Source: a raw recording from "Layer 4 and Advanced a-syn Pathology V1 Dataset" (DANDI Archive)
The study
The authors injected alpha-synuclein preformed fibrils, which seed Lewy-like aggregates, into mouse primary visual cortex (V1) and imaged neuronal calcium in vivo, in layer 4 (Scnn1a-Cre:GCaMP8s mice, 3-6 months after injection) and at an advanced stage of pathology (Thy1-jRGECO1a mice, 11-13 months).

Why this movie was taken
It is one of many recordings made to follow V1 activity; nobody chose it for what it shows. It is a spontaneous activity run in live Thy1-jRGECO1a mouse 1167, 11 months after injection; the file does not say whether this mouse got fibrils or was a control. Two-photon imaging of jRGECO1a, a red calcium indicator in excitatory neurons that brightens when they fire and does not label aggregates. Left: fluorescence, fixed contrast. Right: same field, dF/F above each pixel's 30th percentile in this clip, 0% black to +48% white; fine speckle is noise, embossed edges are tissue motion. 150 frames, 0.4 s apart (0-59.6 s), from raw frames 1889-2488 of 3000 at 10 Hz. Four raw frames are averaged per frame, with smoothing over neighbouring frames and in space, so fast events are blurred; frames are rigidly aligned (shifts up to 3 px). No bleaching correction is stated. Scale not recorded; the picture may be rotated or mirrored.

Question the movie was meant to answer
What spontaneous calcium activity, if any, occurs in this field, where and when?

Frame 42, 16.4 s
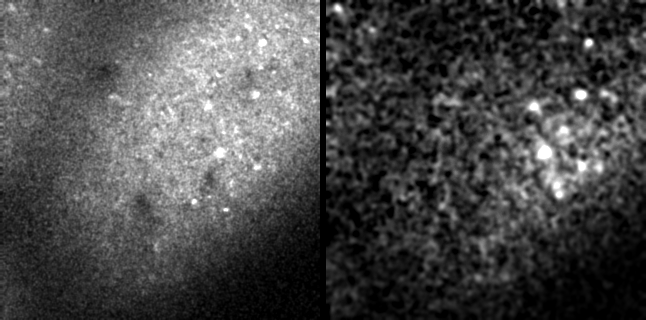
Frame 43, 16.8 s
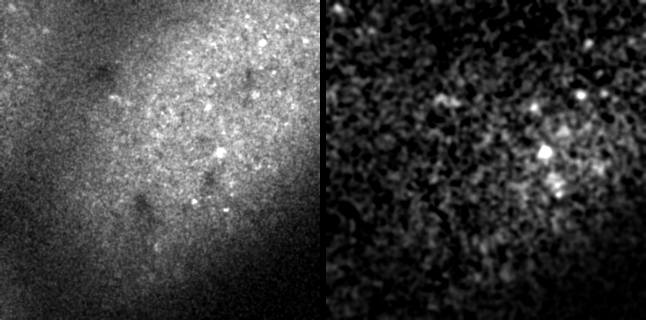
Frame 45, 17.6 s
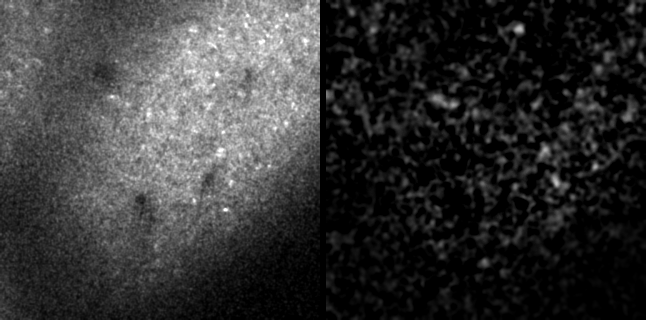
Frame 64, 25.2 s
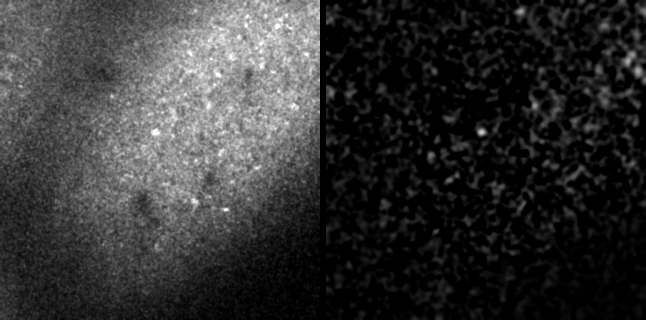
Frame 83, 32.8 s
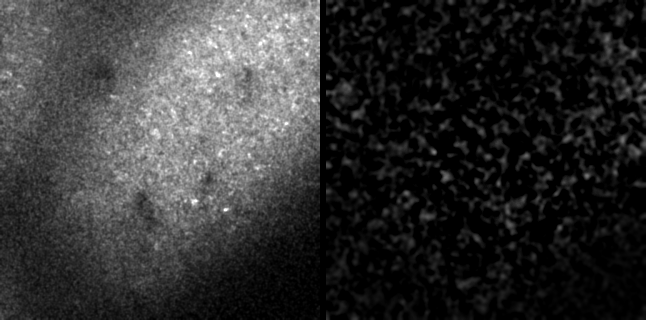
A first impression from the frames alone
The same probable soma lights different branches in different events. Seen: at 16.0-16.8 s the soma saturates with the close pair on one branch, while the site of the opposite vessel-side element is not visibly raised. At 18.4 s the soma brightens with neither branch obvious. At 54.0-54.4 s the opposite branch lights first and strongly, and the streak toward the old pair follows. Inference: if these are dendrites of one cell, calcium invasion is branch-selective and varies between events, possibly because different synaptic inputs drive different branches. The notes identified the branches but did not compare which one lit in each event. Small focus differences could also select one branch.

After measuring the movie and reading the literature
A flashing neighbour, probably not a selective branch
A spot beside a small vessel clearly lights up in one of three bright events of a nearby nerve cell, but it also flashes once while that cell is silent and is about the size of a small cell body, so it is more likely a separate neuron than one branch of a cell that switches branches, although the movie cannot settle this.

What cannot be tested comes first: whether the left spot belongs to the same neuron needs a volume stack, and the movie has one plane and only two strong transients of that spot.

The first reader saw a ring-shaped neuron above a small vessel and thought it lit one descending branch in one event and the other branch later. Part of this holds. The left element is clearly raised in 1 of 3 named soma events: -3% and -2% while the soma rises 29% and 25% at 16-19 s, but +40% when the soma rises 24% at 54 s, where it starts first. Focus and motion do not obviously explain this: residual shifts are at most 0.2 px and landmarks match.

The branches do not swap, however. The upper right element is weak but rises in both main events, and follows the soma better than chance (0 of 139 shifts as good), so it may well be its dendrite.

The left element's other strong transient changes the picture. At 50.0-50.8 s it brightens 35% while the soma sits at -6%. It is compact, about the size of a typical active spot here, and C-shaped in those frames. Outside the 50-55 s period it does not follow the soma (r=0.07). The simplest reading, an inference, is a second neuron.

Joint firing at 54 s needs no shared cell. The whole field brightens 7-8% then, and spots that pair in one event and part in another are as common nearby (19 of 84 ordered pairs) as far apart (277 of 1141), and common in three other movies.

Several results go against me. The bright marks converge on the soma in two frames. Signal drops almost to background midway, but a widened link test is borderline (p 0.046-0.078) and would miss a faint process. The left element also rises weakly at a smaller soma peak near 45 s, where another spot 6 px away is active. At rest it is a crescent, not a ring, and the right element has a similar area.

In mouse cortex most dendritic transients accompany global events and branch-restricted ones are rare, while calcium entry can differ between sister branches. The nearest paper, in V1, reconstructed its cells. The record does not analyse branches, no source paper was found, and the mouse's fibril status is unknown, so nothing here bears on alpha-synuclein. I commit to a separate neuron at about 62%, leave about 15-20% for a local branch event, and score the finding low.

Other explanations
1. Isolated local event in a branch of the same cell (about 20%). For: chevron, L first, borderline link. Against: L fires with the soma silent and stays silent in 2 of 3 named soma events, soma-like size and C-shape, deep mid-path gap; independent events are reported rare (PMC6821494, PMC6974354). Synaptic cause is untested.
2. Dendrite or apical trunk of another cell, cut across (about 13%). Fits independence; the C-shape and size argue weakly against it.
3. Focus change selecting one branch (about 3%). Against: matched landmarks and sharpness. A local tilt within one plane cannot be excluded.
4. Vessel-edge, noise or display artefact (about 2%). Against: L reaches z 9 in left-panel data; 0 inverted-sign spots. PROCESSING: averaging 4 raw frames and 1-2-1 smoothing blur the order of onset and could merge separate events into 'together'; the 8-bit ceiling lowers the soma in event 1; the 60 s excerpt leaves only two L events. None of these would create L's silence in event 1 or its lone transient. A single optical plane could easily make two cells look like one.

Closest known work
Nearest: PMC6974354 (passages opened): mouse V1 layer 5, sibling tuft branches correlate at r=0.92; branch-specific events rare and small. Same area and question; it reconstructed its cells, this movie cannot. 
PMC6821494 (passages opened): motor cortex, most dendritic transients coincide with global events; independent ones are rare, more frequent in L5 tufts than L2/3 dendrites. Same phenomenon as claimed, identified dendrites.
PMC8979587 (passages opened): L2/3 branches differ from sister branches in spike-evoked calcium, tied to branch structure.
PMC8643497 (passages opened): fibril-seeded mice with more, and more synchronous, spontaneous activity in S1; cell bodies, striatal injection.
PMC6181368 (passages opened): Thy1-jRGECO1a lines imaged as V1 cell bodies.
Left as new: nothing beyond one unidentified spot pair.

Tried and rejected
- Streak test: the first, narrow version gave no soma-L link (p=0.51) but was too strict about position; the widened one is borderline and insensitive to faint lines. So the link is neither shown nor excluded.
- Focus explanation: landmarks matched, rejected as the main cause.
- Re-finding the cell in four other movies: different fields.
- R1 and R2 as proof of branch choice: too weak, and R1 rises in both main events.
- Ring profile of L at rest: crescent only, so soma identity stays inferred.

